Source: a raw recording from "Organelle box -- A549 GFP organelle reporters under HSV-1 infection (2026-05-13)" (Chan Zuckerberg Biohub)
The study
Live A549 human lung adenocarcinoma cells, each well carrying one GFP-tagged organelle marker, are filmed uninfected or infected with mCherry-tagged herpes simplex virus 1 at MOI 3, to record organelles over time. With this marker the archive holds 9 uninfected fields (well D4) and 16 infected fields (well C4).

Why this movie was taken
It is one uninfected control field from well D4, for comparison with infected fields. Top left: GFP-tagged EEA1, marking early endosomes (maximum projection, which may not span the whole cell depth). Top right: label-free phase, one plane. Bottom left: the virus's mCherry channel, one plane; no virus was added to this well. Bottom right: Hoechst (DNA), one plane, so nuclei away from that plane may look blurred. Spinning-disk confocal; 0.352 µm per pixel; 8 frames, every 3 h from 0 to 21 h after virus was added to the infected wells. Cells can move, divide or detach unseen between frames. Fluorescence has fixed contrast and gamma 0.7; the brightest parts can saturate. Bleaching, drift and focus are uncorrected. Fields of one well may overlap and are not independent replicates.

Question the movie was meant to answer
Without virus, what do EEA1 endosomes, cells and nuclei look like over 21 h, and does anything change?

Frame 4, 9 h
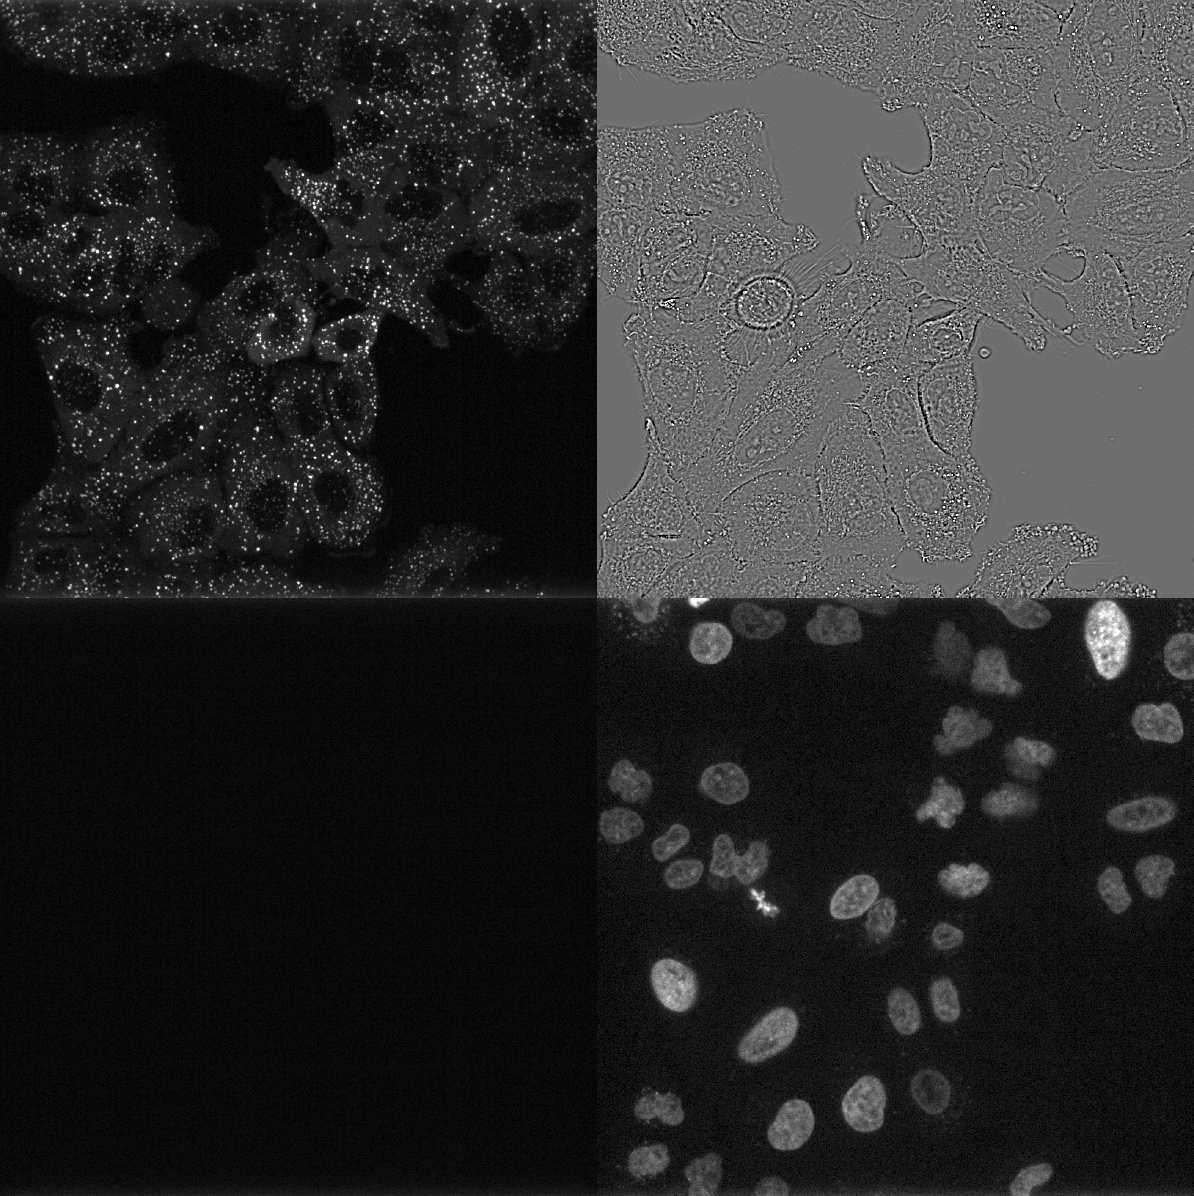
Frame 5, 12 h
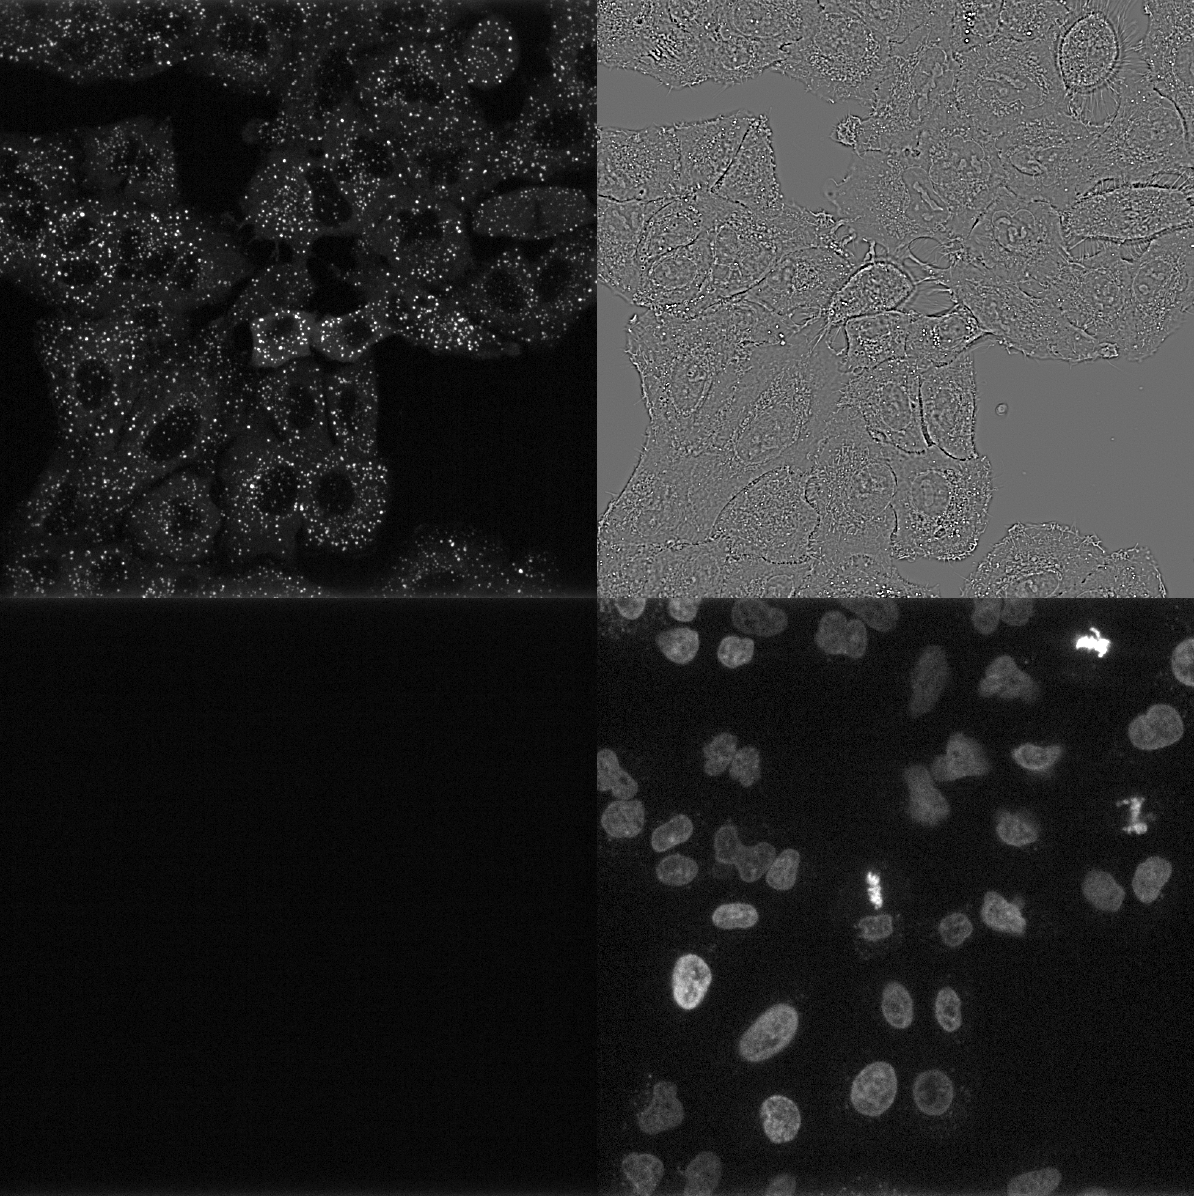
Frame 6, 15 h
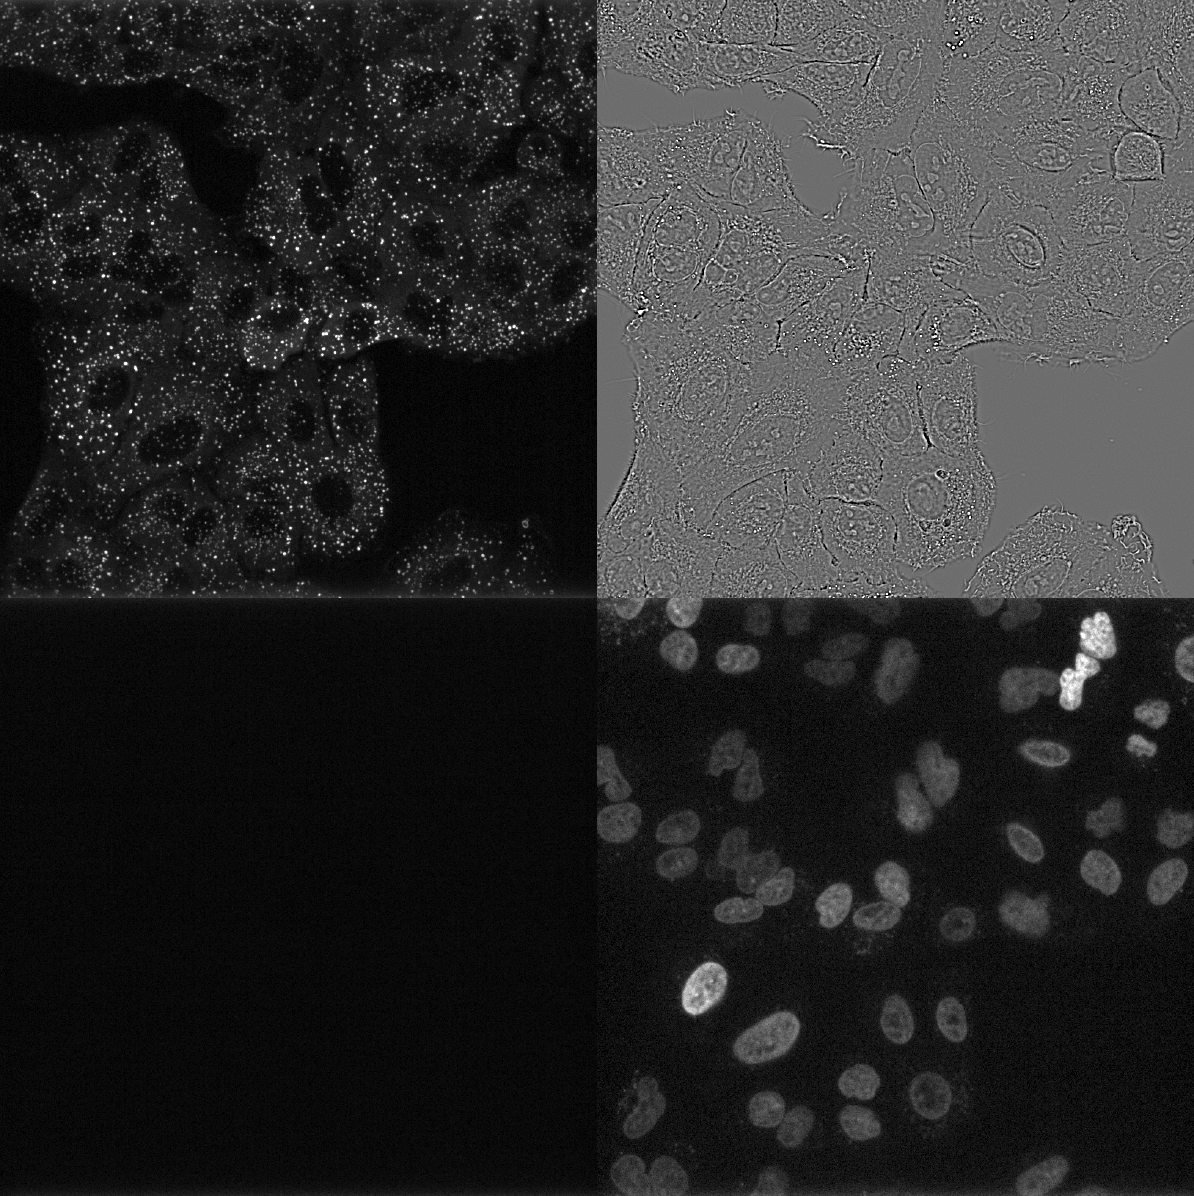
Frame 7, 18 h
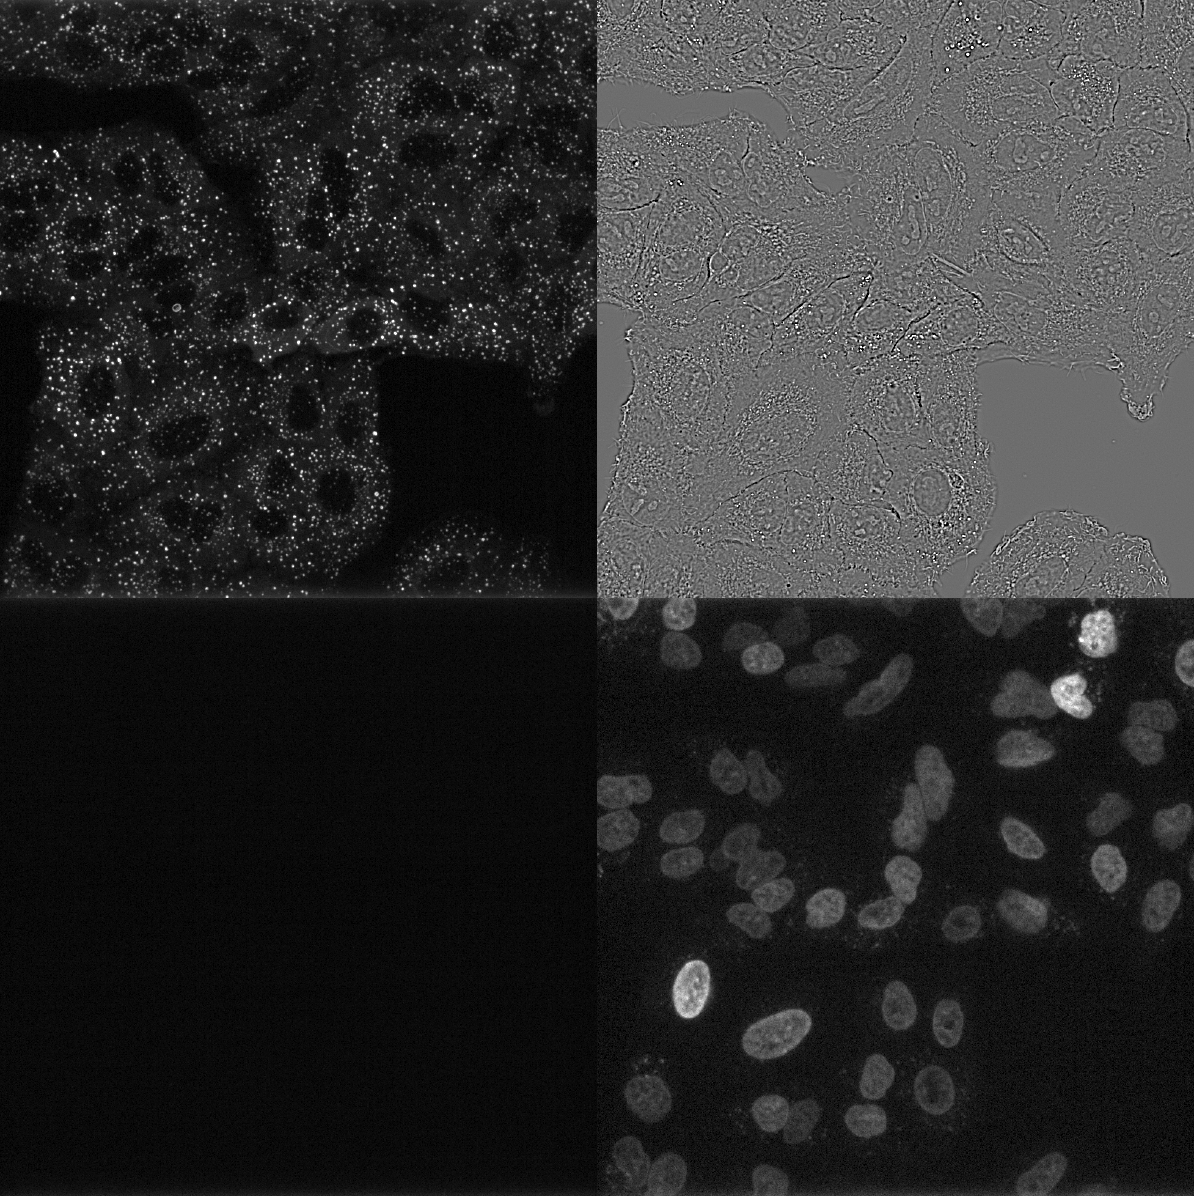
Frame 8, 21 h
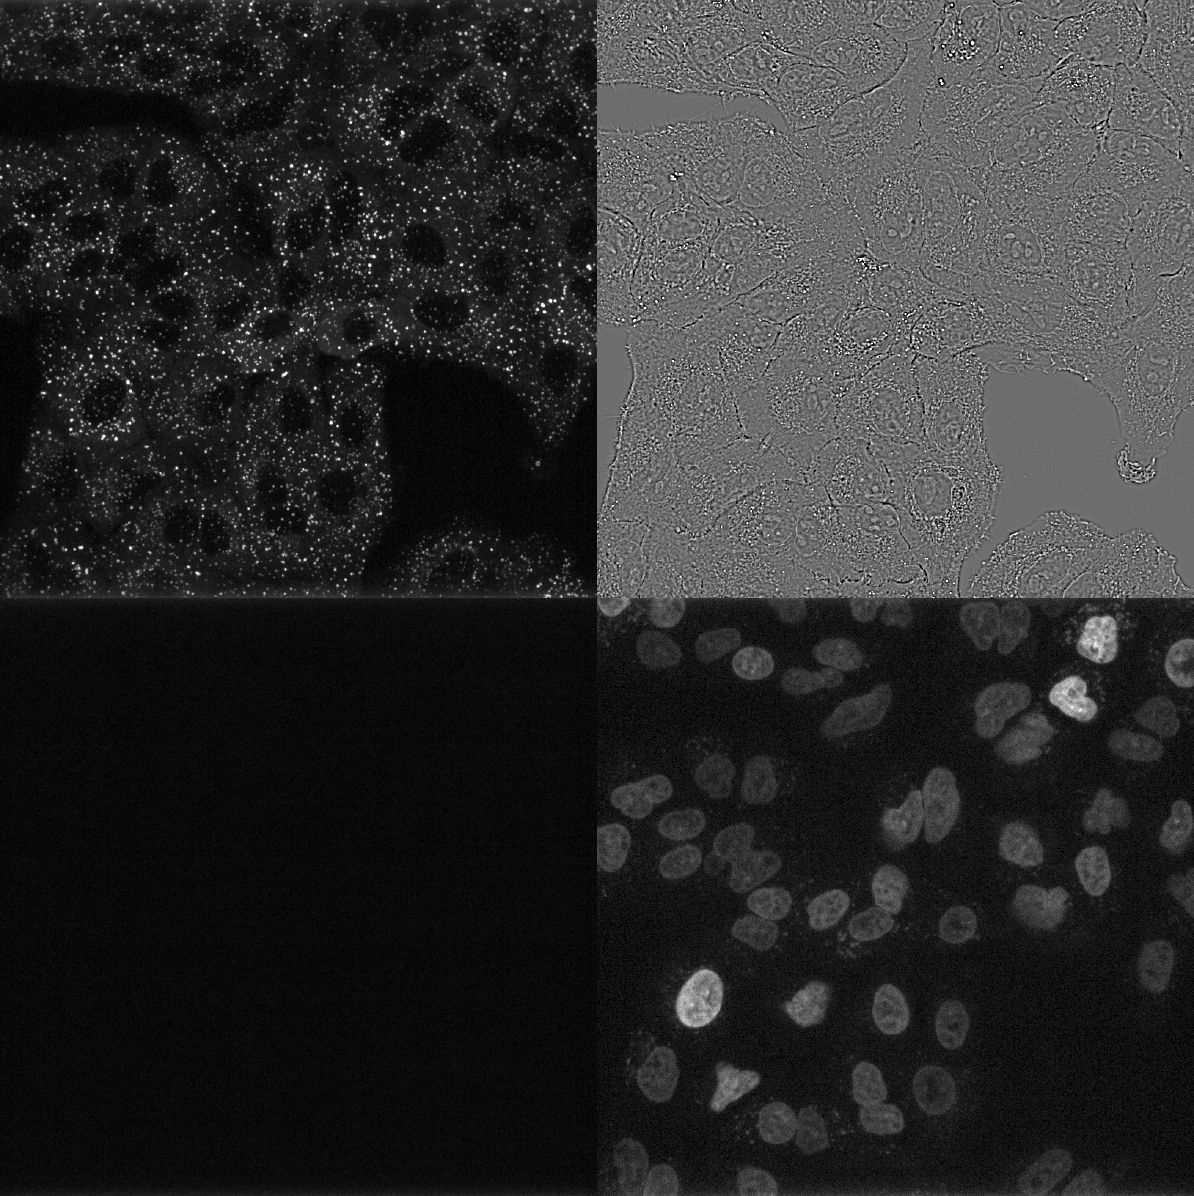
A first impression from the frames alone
Faint Hoechst-channel specks appear outside nuclei late in the movie. At 18-21 h fine specks surround several nuclei, most clearly the bright notched pair at upper right and nuclei in the centre; the cytoplasm looks clean at 0-6 h. The notes do not mention them. Dye trapped in acidic organelles is my leading guess, since Hoechst is a weak base and cells have carried it for many hours. Mitochondrial nucleoids, autofluorescent lysosomes, cytosolic DNA, mycoplasma and bleed-through from EEA1-GFP are alternatives. Any of these would matter, because HSV-1 DNA or released chromatin might be scored in this channel in infected fields.

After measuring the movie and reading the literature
Glowing cytoplasmic specks in the DNA channel
Faint specks around nuclei in the DNA-dye channel of uninfected lung cells are real, are already there in some cells at the start and become more common over 21 hours, and on average they also glow very weakly in the red channel, which fits naturally fluorescent granules better than stray DNA.

The tests that would settle identity are missing: no unstained well, lysosome marker or Hoechst stack exists here. What follows is one well of uninfected A549 cells, four fields, plus two infected fields.

The DNA-dye channel shows more than nuclei. Specks cluster beside some nuclei and fade within about 10 µm; late on, 30% of 321 nucleus objects have three or more and 29% none. They are real: the main movie's cytoplasm holds 11 to 136 per frame and cell-free area 0-1. They include the halo around the bright daughters at upper right. All five other movies show them.

They do not first appear late. Some cells carry them at 0-3 h, and a sister field has 54 at 0 h. They do become commoner, but nuclei also sharpen. My two focus tests disagree. Blurring the last frame to early sharpness removes the excess. A per-nucleus model with sharpness and intensity still leaves a rise of 2.2- to 5.9-fold in 4 of 4 fields, and late exceeds early in 8 of 8 sharpness bins. Since the model compares individual nuclei, I lean to a true rise, about 65%, exaggerated by focus. Early bins are small and cells recur, so this is not proof.

What are they? EEA1-GFP bleed-through finds no support. In the mCherry panel, with no virus added, specks carry a tiny mean peak in 4 of 4 fields and 32 of 32 frames, whereas chromatin foci with more Hoechst contrast carry almost none. Hoechst on DNA should look like chromatin, so DNA alone is unlikely, about 12%. The signal is an average: 396 of 2,060 specks pass a cut that about 206 would pass by chance, so it may come from a subset. In infected fields at 0 h it was not significant (37 specks), and red and blue amplitudes are mostly uncorrelated.

I put broad-spectrum autofluorescent granules first, at about 50%, and Hoechst trapped in acidic organelles second, at about 33%; both may occur. The dye account is helped by the adjusted rise and by a positive intensity term, and hurt by the red signal and by no simple scaling with nuclear dye.

Processing: Hoechst and mCherry are single slices, so projection cannot make these specks; focus can change their number. GFP is a projection, so its overlap tests are diluted. Eight-bit display data limit the red result, though the chromatin control argues against panel crosstalk.

Extranuclear Hoechst dots as a scoring trap are known (PMC12270630). What is left is a caution for this archive: faint blue specks outside nuclei occur without virus.

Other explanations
1) Hoechst trapped in acidic organelles (first reader's lead), about 33%, alone or mixed with autofluorescence. For: perinuclear; sharpness-adjusted rise in 4 of 4 fields; weak base, pKa 7.87/5.81/5.02; +0.55 per doubling of nuclear intensity in the adjusted model. Against: mean red signal; no simple correlation with nuclear Hoechst; multiply protonated Hoechst is weakly fluorescent; acid-induced green form became detectable only at pH 3 and below in fixed cells. Presence at 0 h is not decisive since staining time is not given.
2) DNA (mitochondrial nucleoids, cytosolic chromatin, mycoplasma), about 12%. Against: chromatin lacks the mean red signal; steep perinuclear fall. A non-red DNA subset and mycoplasma are not excluded; no PCR.
3) EEA1-GFP bleed-through: no support. Hoechst at 9,683 main-movie GFP puncta is 6.82 at centre and 6.84 at 5 px; in the other three fields 7.10 vs about 7.02, an excess of under 0.1 grey against about 16 at specks. 5.2% of main specks lie within 2 px of a GFP punctum, 6.3% by chance. Against this: mean GFP is slightly raised at specks pooled over fields.
4) Noise: excluded by cell-free counts of 0-1 per frame in the main movie.
5) Rise wholly due to focus: about 35%. The blur test favours it; the per-nucleus model and bins oppose it. Sharpness is only a proxy for plane height.

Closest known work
Nearest opened: PMC12270630 (passages read): Hoechst dots outside nuclei in B16 and MDA-MB-231 cells, scored as mycoplasma or as cytoplasmic-DNA false positives. Same: extranuclear Hoechst dots confuse scoring. Different: no time course, no red-channel test, other cells. Left as new: only the timing in this A549 set and the weak mean red signal.
PMC7674423 (passages read): Hoechst protonation and pH-dependent fluorescence in bacteria and liposomes. PMC4246133 (passages read): acid/UV green form of Hoechst 33258. PMC6143240 (passages read): live dyes for mitochondrial nucleoids; Hoechst used as a nuclear mark. PMC11468280 (passages read): long imaging with low-dose Hoechst; specks not found in passages returned. PMC8979101 (correction notice, title/abstract only, not opened): lysosomal sequestration of weak bases. Lipofuscin literature was not searched (limit reached).

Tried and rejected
DoG>1.2 threshold counted noise equally in cells and empty areas; dropped. A mean-minus-median GFP measure was biased; replaced by mean-minus-mean with a shifted null. Overlap with EEA1 puncta: chance. My first reading, that focus explains most of the rise, was weakened by the per-field model and withdrawn. Positive control: 64-81 of 100 injected spots (peak 15 grey, sharp) recovered in frame 1 of four fields; this shows the detector works, not that native specks were in focus.

